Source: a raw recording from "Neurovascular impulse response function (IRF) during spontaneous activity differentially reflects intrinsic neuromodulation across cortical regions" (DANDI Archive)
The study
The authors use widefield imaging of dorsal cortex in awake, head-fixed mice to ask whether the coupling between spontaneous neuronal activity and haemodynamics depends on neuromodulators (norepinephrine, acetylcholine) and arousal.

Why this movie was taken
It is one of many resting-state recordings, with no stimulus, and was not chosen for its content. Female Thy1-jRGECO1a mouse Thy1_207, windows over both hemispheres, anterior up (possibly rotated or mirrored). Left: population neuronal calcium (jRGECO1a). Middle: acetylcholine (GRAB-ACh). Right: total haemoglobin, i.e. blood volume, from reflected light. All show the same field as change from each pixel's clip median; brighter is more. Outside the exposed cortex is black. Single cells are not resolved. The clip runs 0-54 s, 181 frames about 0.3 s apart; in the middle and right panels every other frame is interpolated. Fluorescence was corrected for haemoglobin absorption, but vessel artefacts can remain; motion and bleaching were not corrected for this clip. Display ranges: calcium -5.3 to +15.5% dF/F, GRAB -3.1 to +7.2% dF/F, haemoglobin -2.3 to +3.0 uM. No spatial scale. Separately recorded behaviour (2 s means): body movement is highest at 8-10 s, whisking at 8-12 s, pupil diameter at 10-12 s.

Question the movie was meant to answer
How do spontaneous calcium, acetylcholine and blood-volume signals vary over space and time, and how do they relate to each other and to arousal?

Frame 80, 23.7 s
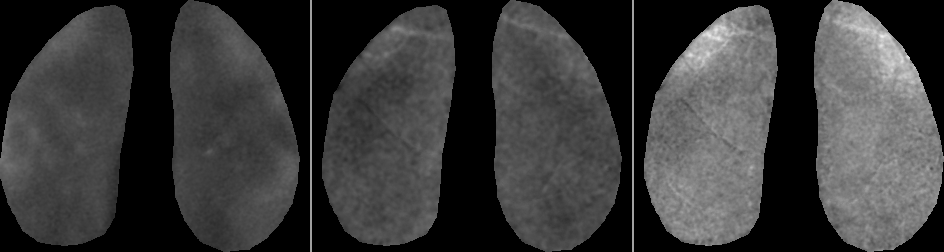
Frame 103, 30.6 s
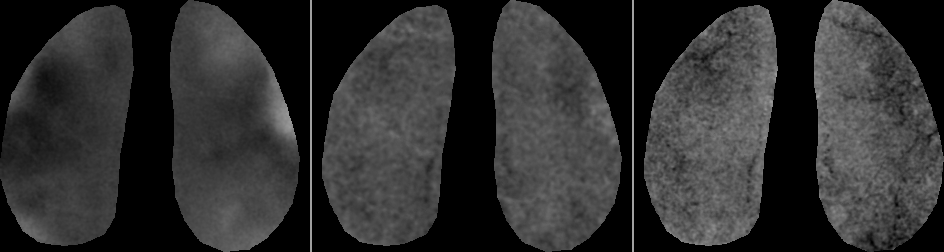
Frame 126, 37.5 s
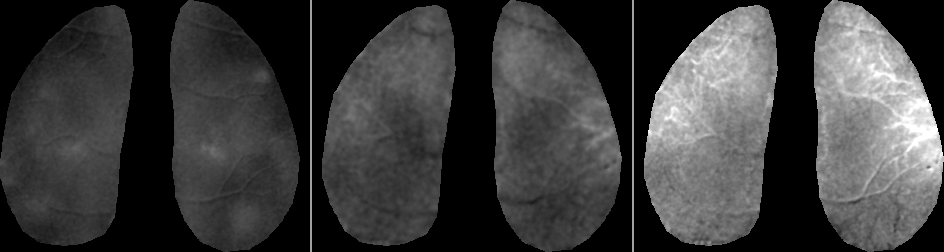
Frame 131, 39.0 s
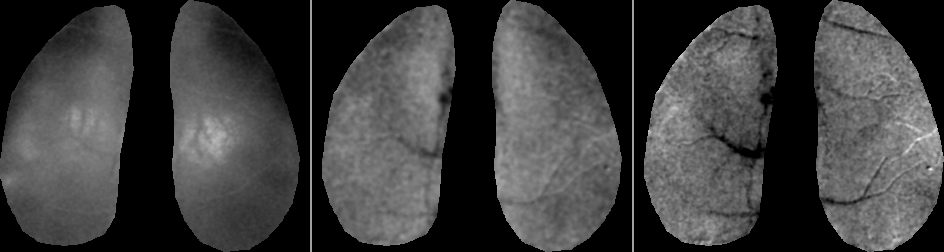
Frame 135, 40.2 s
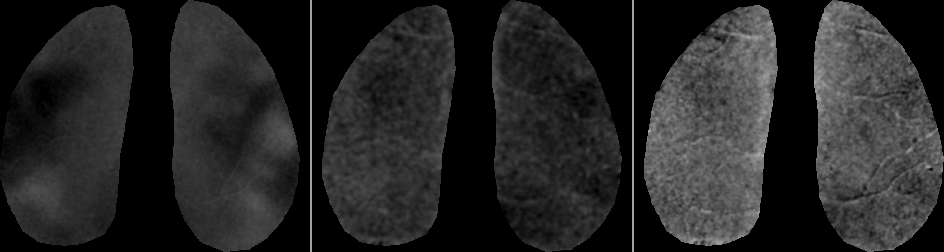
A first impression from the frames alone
The same lateral site fires strongly twice, but only the second bout fills its local vessels. Seen: the lateral site fires strongly at 21.6 and 23.1 s, but through 23.7 s blood volume is raised mainly anterolateral to it and is not clearly raised at the site. At 36.9 s the same territory fires, and by 37.5 s branching vessels there are strongly filled and stay visible to 39.0 s. GRAB-ACh is not obviously different before the two bouts. Inference: coupling at one site may depend on recent history. Silences between the early volleys (the site is dark at 24.6 s), noradrenergic tone or the vessels' starting volume could cancel or gate dilation. Simpler alternative: the integrated firing was larger at 36.3-36.9 s. This bears directly on whether coupling is fixed.

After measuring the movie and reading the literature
The "silent" first bout did draw blood
A patch of mouse cortex that seemed to fire without drawing blood did draw a little about a second after the first reader stopped looking; two later, more concentrated bursts drew about three times as much, and this sparsely sampled clip cannot show that recent history caused the difference.

When cortex fires, nearby vessels normally fill about a second later. The first reader saw one lateral patch fire twice and fill its vessels only the second time, and suggested that coupling depends on recent history.

The test needed was whether one fixed kernel predicts both bouts. It came out mixed, and against a clean answer: amplitude is missed for the later bouts (last-bout peak 0.94 uM predicted, 1.53 observed, residual SD 0.22), and kernels from all five other movies also underpredict them.

What is seen. The patch fires at 21.6 and 23.1 s and at 36.3-36.9 s. Blood volume there rose after 3 of 3 bouts, not one of two. The first rise peaks at 24.0-24.6 s, after the reader's last frame and around a third volley. It is small, 0.40 uM, and 11% of quiet windows match it; but its map fits the calcium prediction better than 25 of 25 other times. A bout at 31.8-33.0 s, not mentioned, gave 1.22 uM, equal to the 1.25 uM at 37 s. So "only the second bout" is wrong; "much weaker the first time" is right.

Integrated firing was similar across bouts; its timing was not. The first was three isolated frames with dips between, the later ones continuous. A fixed kernel reproduces that order and time course: r = 0.80 and 0.93 inside held-out bouts, and a free-form kernel gives the observed threefold ratio while scaling all three bouts about twofold too low. In 6 of 6 movies local blood volume follows local calcium beyond every time shift.

History is not supported: over 207 events in six movies the unexplained part is unrelated to prior local calcium (rho 0.05, p = 0.46). Against my reading, the site alone leans that way (rho 0.69, p = 0.058, n = 8), and starting local blood volume does correlate (rho 0.23, p = 0.001), although slow persistence of the signal would do that.

What is untested is why the later bouts exceed prediction. Calcium is kept one frame in three; alternate frames move predictions by 0.6-0.9 uM, so undersampling is a sufficient but unproven cause. Norepinephrine, the source's candidate, was not imaged here; the one NE movie, from another mouse, gave no support.

Ordinary coupling with differently timed input is my best reading (about 65%, inference). Linear prediction of spontaneous blood volume is already published. Only the full 10 Hz recording could show whether a gain change remains.

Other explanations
1. Slow gain change, e.g. falling noradrenergic tone (about 15%). For: spatial calcium-to-Hb slope is about 2 at 31.8-33.0 and 37.8 s, 0.9-1.6 at 21-25 s; pupil falls from about 30 to 26. Against: slope is only 0.82 at 35.4 s, between the two strong bouts, and 0.6-0.8 at 47-50 s at similar pupil; slope vs pupil rho -0.16, p = 0.43 here; three same-mouse movies -0.22, p = 0.06, overlapping windows. NE was not imaged in this mouse. In the one NE movie (another mouse, 32 events) residual vs prior NE is rho 0.12, p = 0.52; vs NE during the event 0.35, p = 0.052, opposite in sign to constriction and open to Hb contamination.
2. Recent history (about 8%). Against: residual vs prior local calcium rho 0.05, p = 0.46, 207 events, 6 movies, 4 mice. For: at this site alone rho 0.69, p = 0.058, n = 8, and a first, smaller tally of 88 events gave 0.19, p = 0.08. Starting local Hb does correlate: rho 0.23, p = 0.001 over 207 events, which the 88-event tally missed. The residual is not baseline-corrected, so slow Hb persistence alone would give this; starting volume (-0.06, -0.24, 0.10 uM) does not order the three bouts.
3. Supralinear response to sustained or wider firing (about 10%): fits the later bouts, but pooled predicted-observed relations are near linear.
4. Acetylcholine (about 2%): residual vs local GRAB excess rho 0.54, but GRAB shares Hb's fine vessel pattern (r 0.75-0.79); prior ACh rho about 0.
5. Motion: vessel edge pairs occur (frames 85, 125), but the rises are regional and last several real frames.

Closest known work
Nearest: PMC9235295 (opened): spontaneous single-trial blood-volume signals in awake mice are well predicted by one linear filter of firing, mainly below 0.3 Hz. Same: a fixed kernel, brief volleys smoothed out. Differs: ultrasound and Neuropixels. Left as new here: nothing established; only an untested twofold excess in two bouts.
Dandiset 001543 record (opened): same data; fixed kernel fails in high arousal. These bouts fall at ordinary to low pupil.
PMC10592480 (opened): widefield neural events are followed by HbT rises in almost all regions, consistent with a gamma kernel; no bout-by-bout gain test.
PMC4922613 (opened): local plus large pupil-linked global blood-volume components; visual stimuli, no calcium.
PMC9780254 (opened): astrocytes amplify responses to sustained (30 s), not brief (5 s), stimuli; far longer than these bouts.
PMC7758068 (opened): arousal state changes blood-volume amplitude; sleep.
PMC11177117 (opened): imaging system with the same sensors; no gain test.

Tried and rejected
Raw kernel fit without global subtraction: r = 0.45, and r about 0 inside the last bout, because global swings dominate. So all kernel results here rest on global subtraction. A first step measure for the last bout used a baseline overlapping the middle bout's decay; replaced. The first residual tally (88 events, 4 movies) was superseded by 207 events in 6 movies; tiles are not independent, so p-values are optimistic. Other-movie kernel r values: one movie (rec_16137743) is only 0.40. At a check, whole lateral strips fit worse (r -0.12 to 0.63) than the site.

Could processing have made it? Partly. Subsampling calcium without averaging can create or hide amplitude mismatches; Hb has one real frame per 0.6 s; each pixel's clip median sets zero; the site touches the mask edge, so its full area is unseen; smoothing and 8-bit storage are minor. The reader's end frame made the first bout look unanswered.

